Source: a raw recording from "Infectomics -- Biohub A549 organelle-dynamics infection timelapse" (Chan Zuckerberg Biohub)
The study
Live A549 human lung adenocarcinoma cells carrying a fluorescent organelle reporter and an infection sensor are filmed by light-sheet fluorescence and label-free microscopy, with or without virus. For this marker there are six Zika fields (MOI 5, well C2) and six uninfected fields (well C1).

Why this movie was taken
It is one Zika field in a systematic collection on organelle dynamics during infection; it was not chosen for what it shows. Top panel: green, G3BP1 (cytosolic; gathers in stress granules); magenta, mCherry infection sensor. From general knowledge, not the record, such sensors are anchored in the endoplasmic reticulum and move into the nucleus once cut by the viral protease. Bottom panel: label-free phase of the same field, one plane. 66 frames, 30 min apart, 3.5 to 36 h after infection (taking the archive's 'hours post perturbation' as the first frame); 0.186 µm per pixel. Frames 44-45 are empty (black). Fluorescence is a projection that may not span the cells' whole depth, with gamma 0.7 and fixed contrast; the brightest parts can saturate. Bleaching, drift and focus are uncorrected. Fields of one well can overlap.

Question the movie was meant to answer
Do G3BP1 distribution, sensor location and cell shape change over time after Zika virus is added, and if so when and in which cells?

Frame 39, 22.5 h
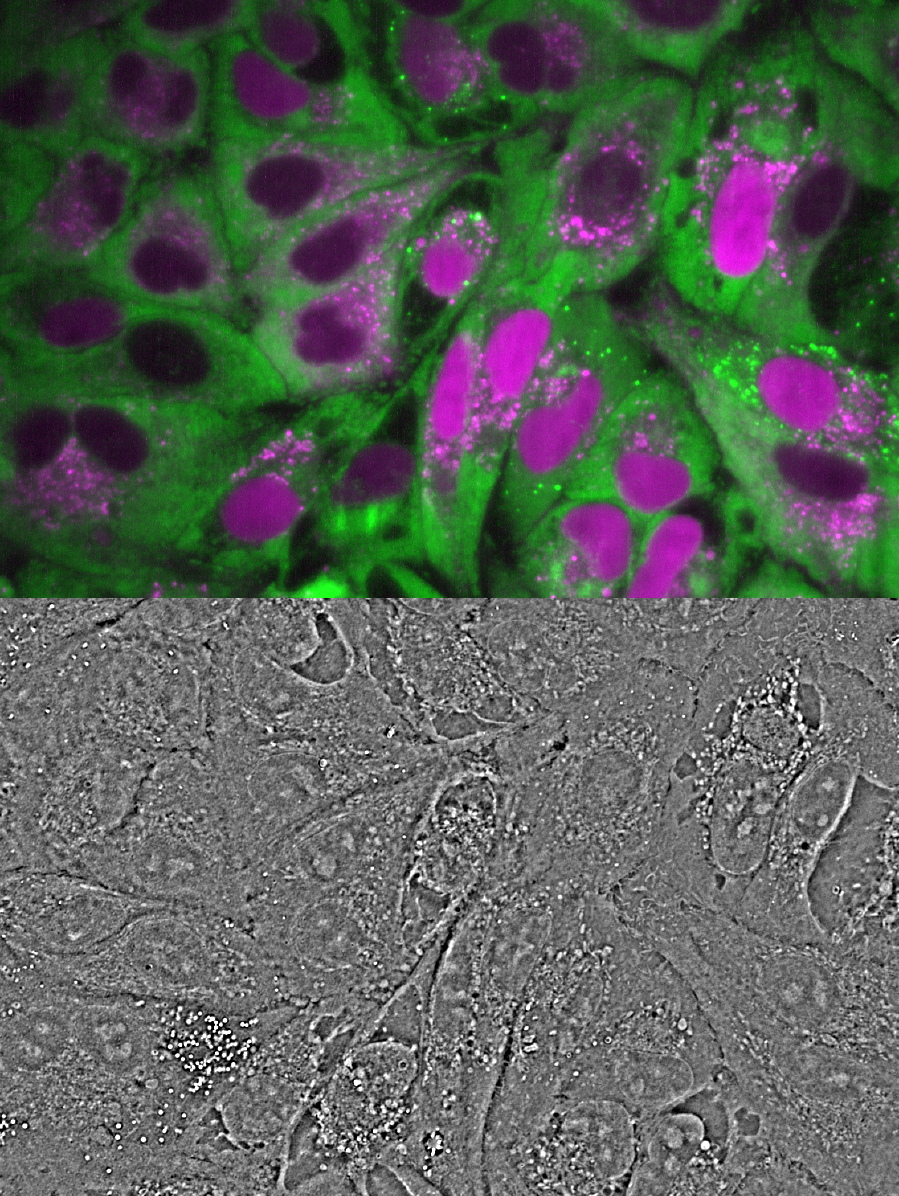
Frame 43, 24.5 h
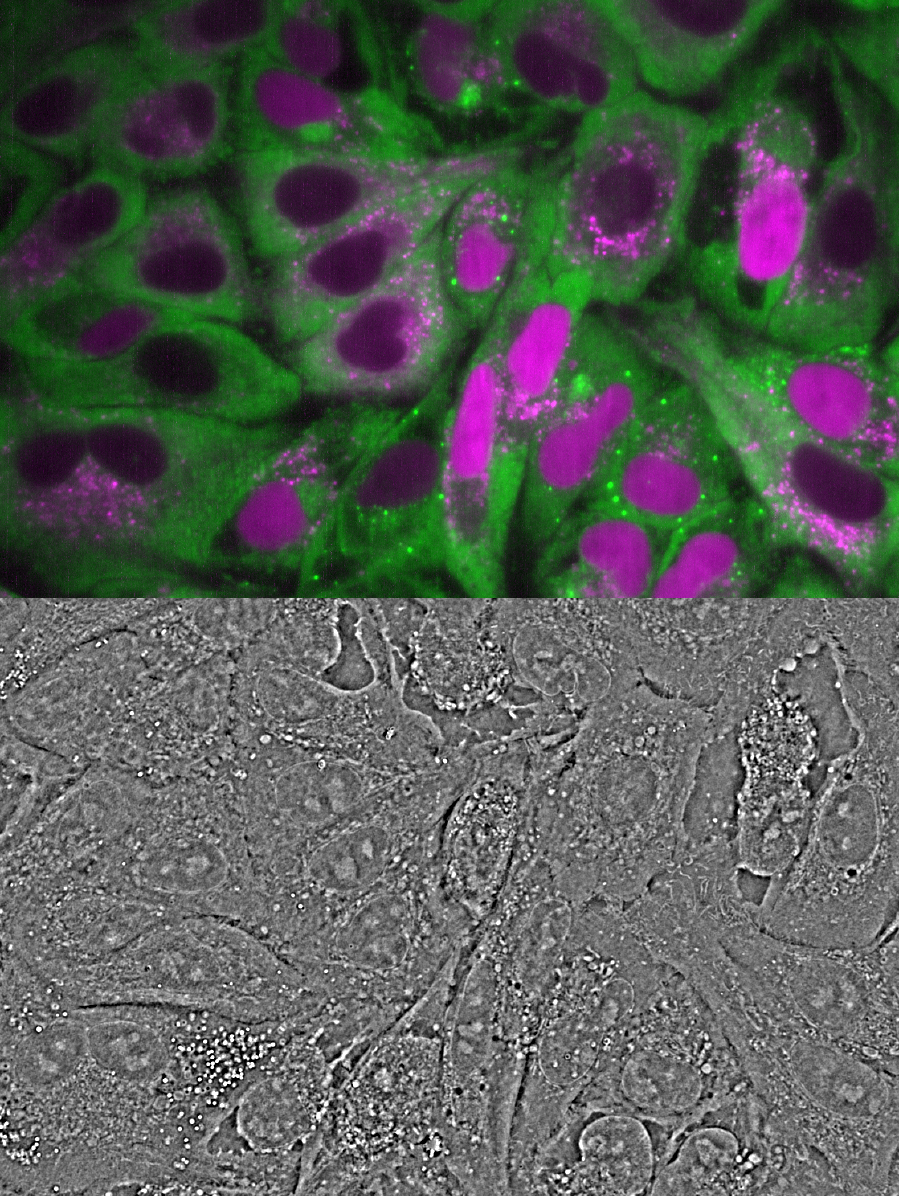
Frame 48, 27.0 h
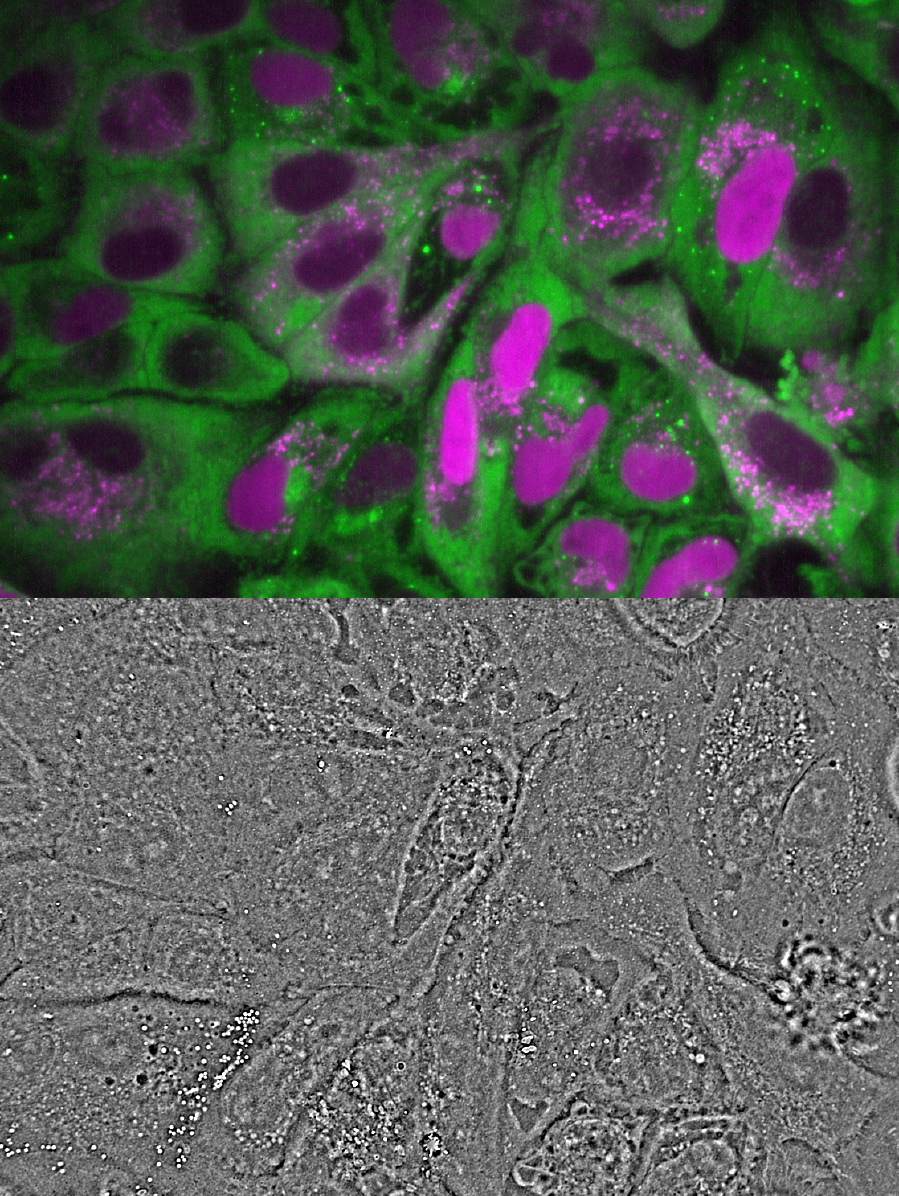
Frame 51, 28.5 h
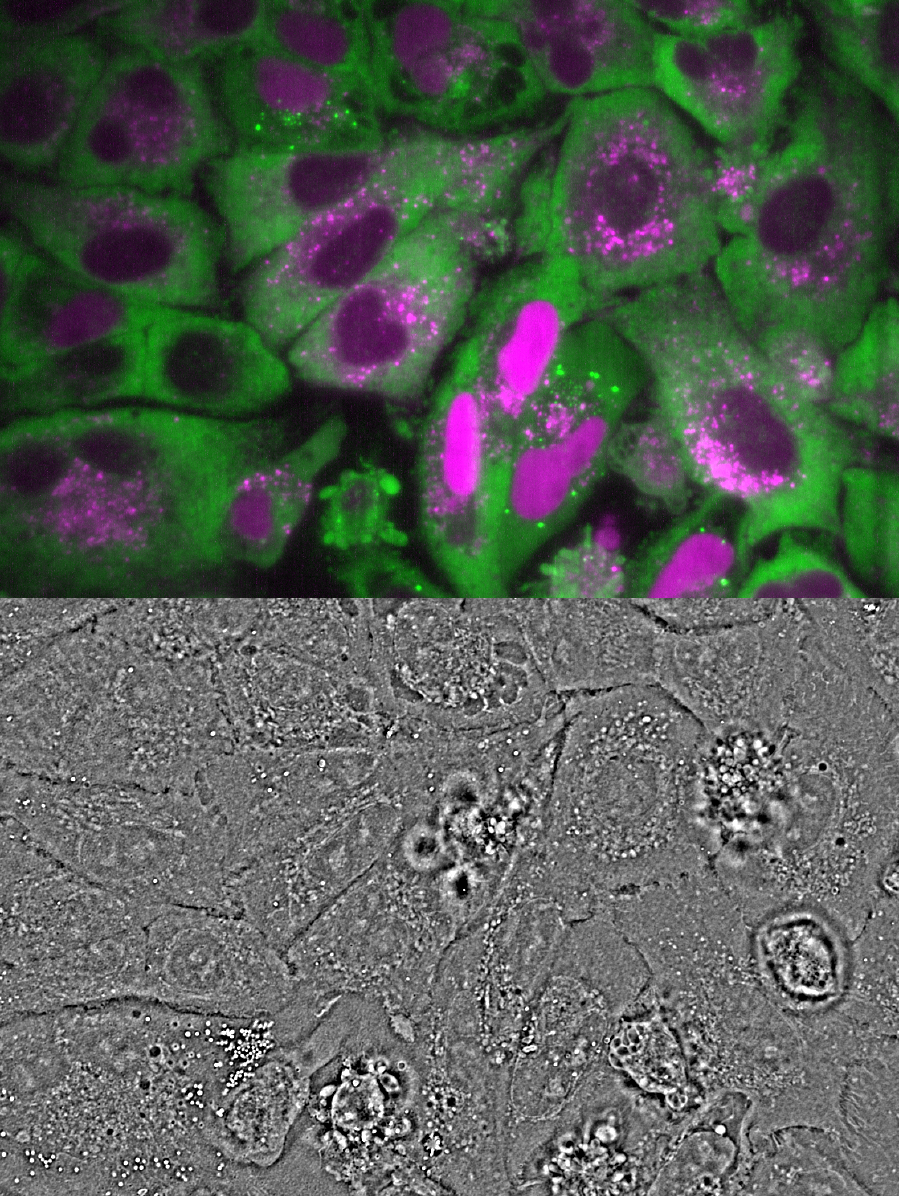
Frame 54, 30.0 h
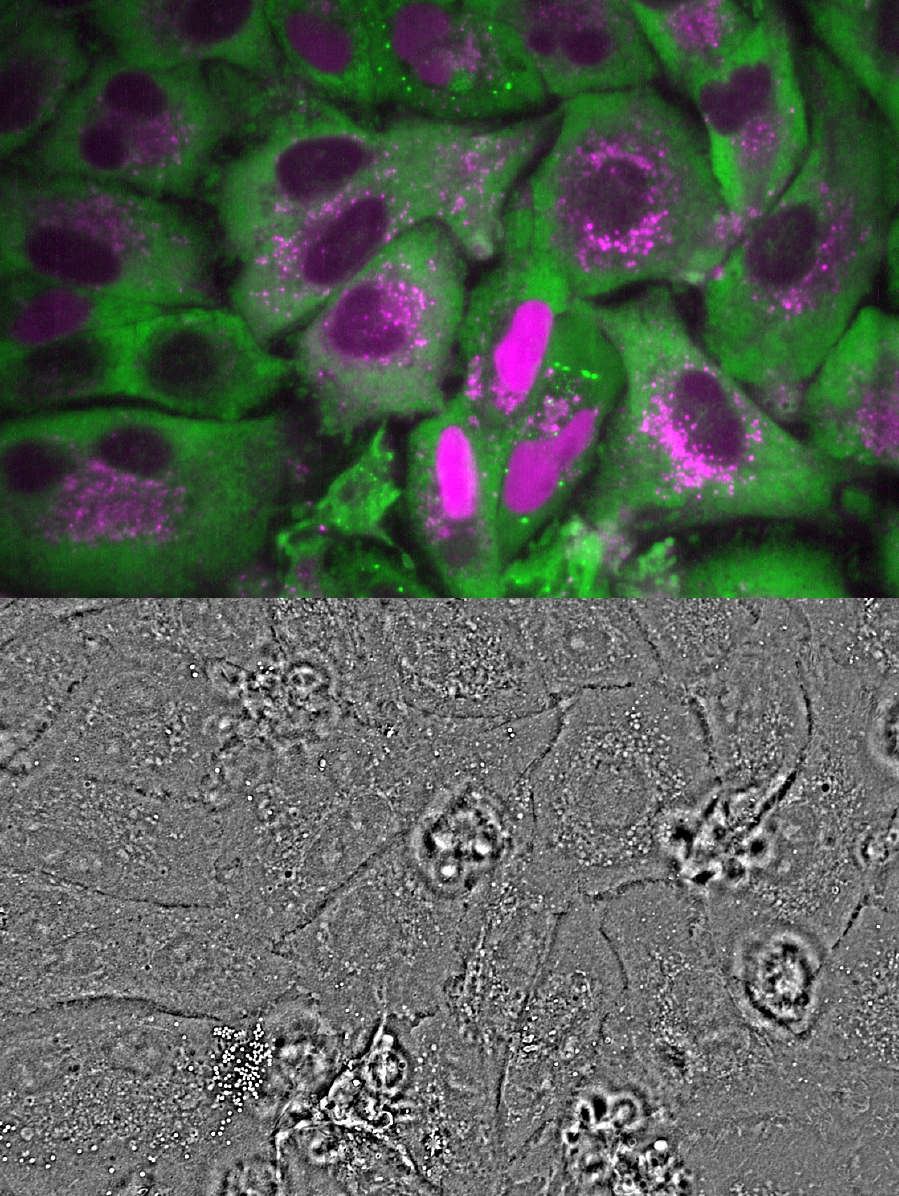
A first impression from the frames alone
Nuclear mCherry seems to stall in granule-forming cells but keeps rising in granule-free ones. Seen: near 21 h the neighbour's nucleus is only modestly dimmer than the paired nuclei. After it forms G3BP1 granules at 22.0 h its nucleus barely brightens through 30.0 h, while the paired nuclei, without clear granules, climb to near saturation and outlive it. The narrow cell's nucleus also looks dimmer at 26.5-27.5 h than while compact at 20-23.5 h. Known: stress granules usually accompany translation arrest. Inference: arrest may limit new sensor and viral protease, so nuclear brightness would integrate translation history as well as infection. This could partly explain why brightness did not predict death. The brightest cell, which formed small granules late while still very bright, is a partial exception.

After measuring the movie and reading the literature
Infection sensor's stall is not shown granule-specific
In Zika-infected lung cells one cell's nuclear infection signal levels off as it forms stress granules, but its sister cell levels off with it about 2.5 hours before forming granules of its own, and across seven granule-forming cells the later brightening is no slower overall than in thirteen cells called granule-free.

Tests that could not be run come first: there is no translation label and no unsaturated 3D signal, so neither translation arrest nor true sensor content was measured. Granule-free status was judged by eye, and the Zika fields all come from one well and may overlap.

In these cells an infection sensor moves into the nucleus as the virus acts. The first reader saw a cell, N, stop brightening after forming G3BP1 granules at 22 h while two neighbours climbed to saturation, and proposed that granule-linked translation arrest limits the sensor.

The contrast exists. N goes from 0.46 to 0.48 between 21 and 24.5 h; the pair goes from 0.60 and 0.67 to 0.92 and 0.84 by 28 h. N then rises again to 0.59 by 30 h. Part of the difference is compaction of A: corrected mean-times-area gains are 13% for N and 26-31% for the pair.

The best test is one sister pair. N and M come from a division at 17.5-18 h. Green spots jump beside N at 22 h and beside M only at 24.5 h. Between those times both nuclei are nearly flat, and their ratio stays at 1.03-1.09. M slowed before it had granules. That argues against granules as the cause but not against a shared upstream stress response.

Across seven granule-forming cells in four fields, ranks of the later slope among 13 granule-free nuclei average 0.46, where 0.5 means no effect; three of seven are at or above mid-rank and four below. Two of seven plainly keep brightening for hours after onset. One cell in another field and the narrow cell dim, but both are lost soon after.

Several measurements favour the first reader. After correction N's break falls at its granule onset; the sister ratio dips 3-5% while only N has granules; and only 3 of 13 granule-free nuclei lose more than half their slope after correction, though 11 of 13 do in raw values. So N and M slow more than most cells, and I withdraw any claim that most infected cells slow alike.

The data processing could produce part of this. Two of two uninfected fields dim over the same frames and recover, and a black-level step runs from frame 31 to 61. Projection, gamma, saturation and changing nuclear shape each distort brightness as a measure of amount.

In print, low viral reporter in granule-positive A549 cells is known for Sendai virus (PMC10695362); Zika did not arrest translation in A549 in one study (PMC10653888), and flaviviruses uncouple translation repression from granules in another (PMC5225315).

Verdict: the pattern around N is real, a granule-specific stall is not shown, and a small effect is not excluded.

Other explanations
R1. Shared acquisition dip: SEEN in 2 of 2 uninfected fields. Removes much of the apparent general plateau (below-half slowing 11 of 13 raw, 3 of 13 corrected) and part of N's; does not explain N versus A/B. Focus, lamp or bleaching cause unknown.
R2. Nuclear compaction concentrates sensor: SEEN in A, less in B; explains part of the contrast.
R3. Depletion of a cell-specific pool of uncut sensor, or inherited sister state: fits N and M slowing together; UNTESTED.
R4. Host translation shutoff independent of granules: reported in print (PMC5225315), disputed for Zika in A549 (PMC10653888); UNTESTED here.
R5. Upstream stress response slowing both sisters, with granules a later sign: fits M slowing before granules; UNTESTED, about 15%.
R6. Granules or linked arrest stall the sensor (first reader): about 15%; fits N's corrected break, 'a' of 002000 and the narrow cell, not M, R or 001000 'd'.
R7. Dying explains dimming in the narrow cell and 002000 'a', both lost soon after; inferred.

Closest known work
Nearest, opened: PMC10695362. G3BP1-GFP A549 filmed with Sendai virus carrying a fluorescent reporter; granule-positive cells show low viral reporter, rising when granules disassemble, with translation inhibition by puromycin. Same: A549, live G3BP1, single cells, infection reporter. Differs: virus, copy-back genomes, reporter encoded by the virus rather than a host sensor cut by viral protease. Left as new here: only a Zika sister-pair observation without a positive effect.
Opened: PMC10653888, Zika in A549, eIF2alpha phosphorylation peaks at 24 h but no translation arrest with Zika. PMC5225315, dengue/Zika translation repression uncoupled from granules; not live single-cell. PMC13497286, live granule kinetics with MHV and SFV.
Not opened, abstracts only: PMC9640912 (dengue ER-to-nucleus reporter), PMC6613768, PMC10830107, PMC11236161 (Zika/flavivirus and granules).

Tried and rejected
A first threshold/watershed merged nuclei with puncta; replaced by seeded tracks and core medians. Not used: A and B before frame 35 for single values (though their 28-36 slopes, in checks, include these poor frames), low-sensor cells (000000 'e', 'f' before 57, 'neg'; 002000 'neg1'), and tracks after death. Cells P, Q and L are dropped as granule-free examples: spots near P and Q are ambiguous and L was not counted. Spot counting at the lower threshold (0.08) was too noisy to use; at 0.12 it finds N's onset, but spots near A and B cannot be assigned securely (B shows 9, 7 and 9 at frames 38, 49, 50, when N's cytoplasm beside it has granules), so their granule-free status is by eye, as for the other 11. Control correction is approximate, applied across wells and includes real ER-sensor changes; both versions are given. Breakpoints are unstable (N 32.0 raw, 37.5 corrected). 000000 'f' rose just before granules at 59 then was flat, which would favour the first reader, but its track starts at 57 and the black level steps at 61, so it is outside the 7. The loop in a check also read two movies already decoded in the sandbox (other3, other9) that I had not opened; no conclusion uses them.

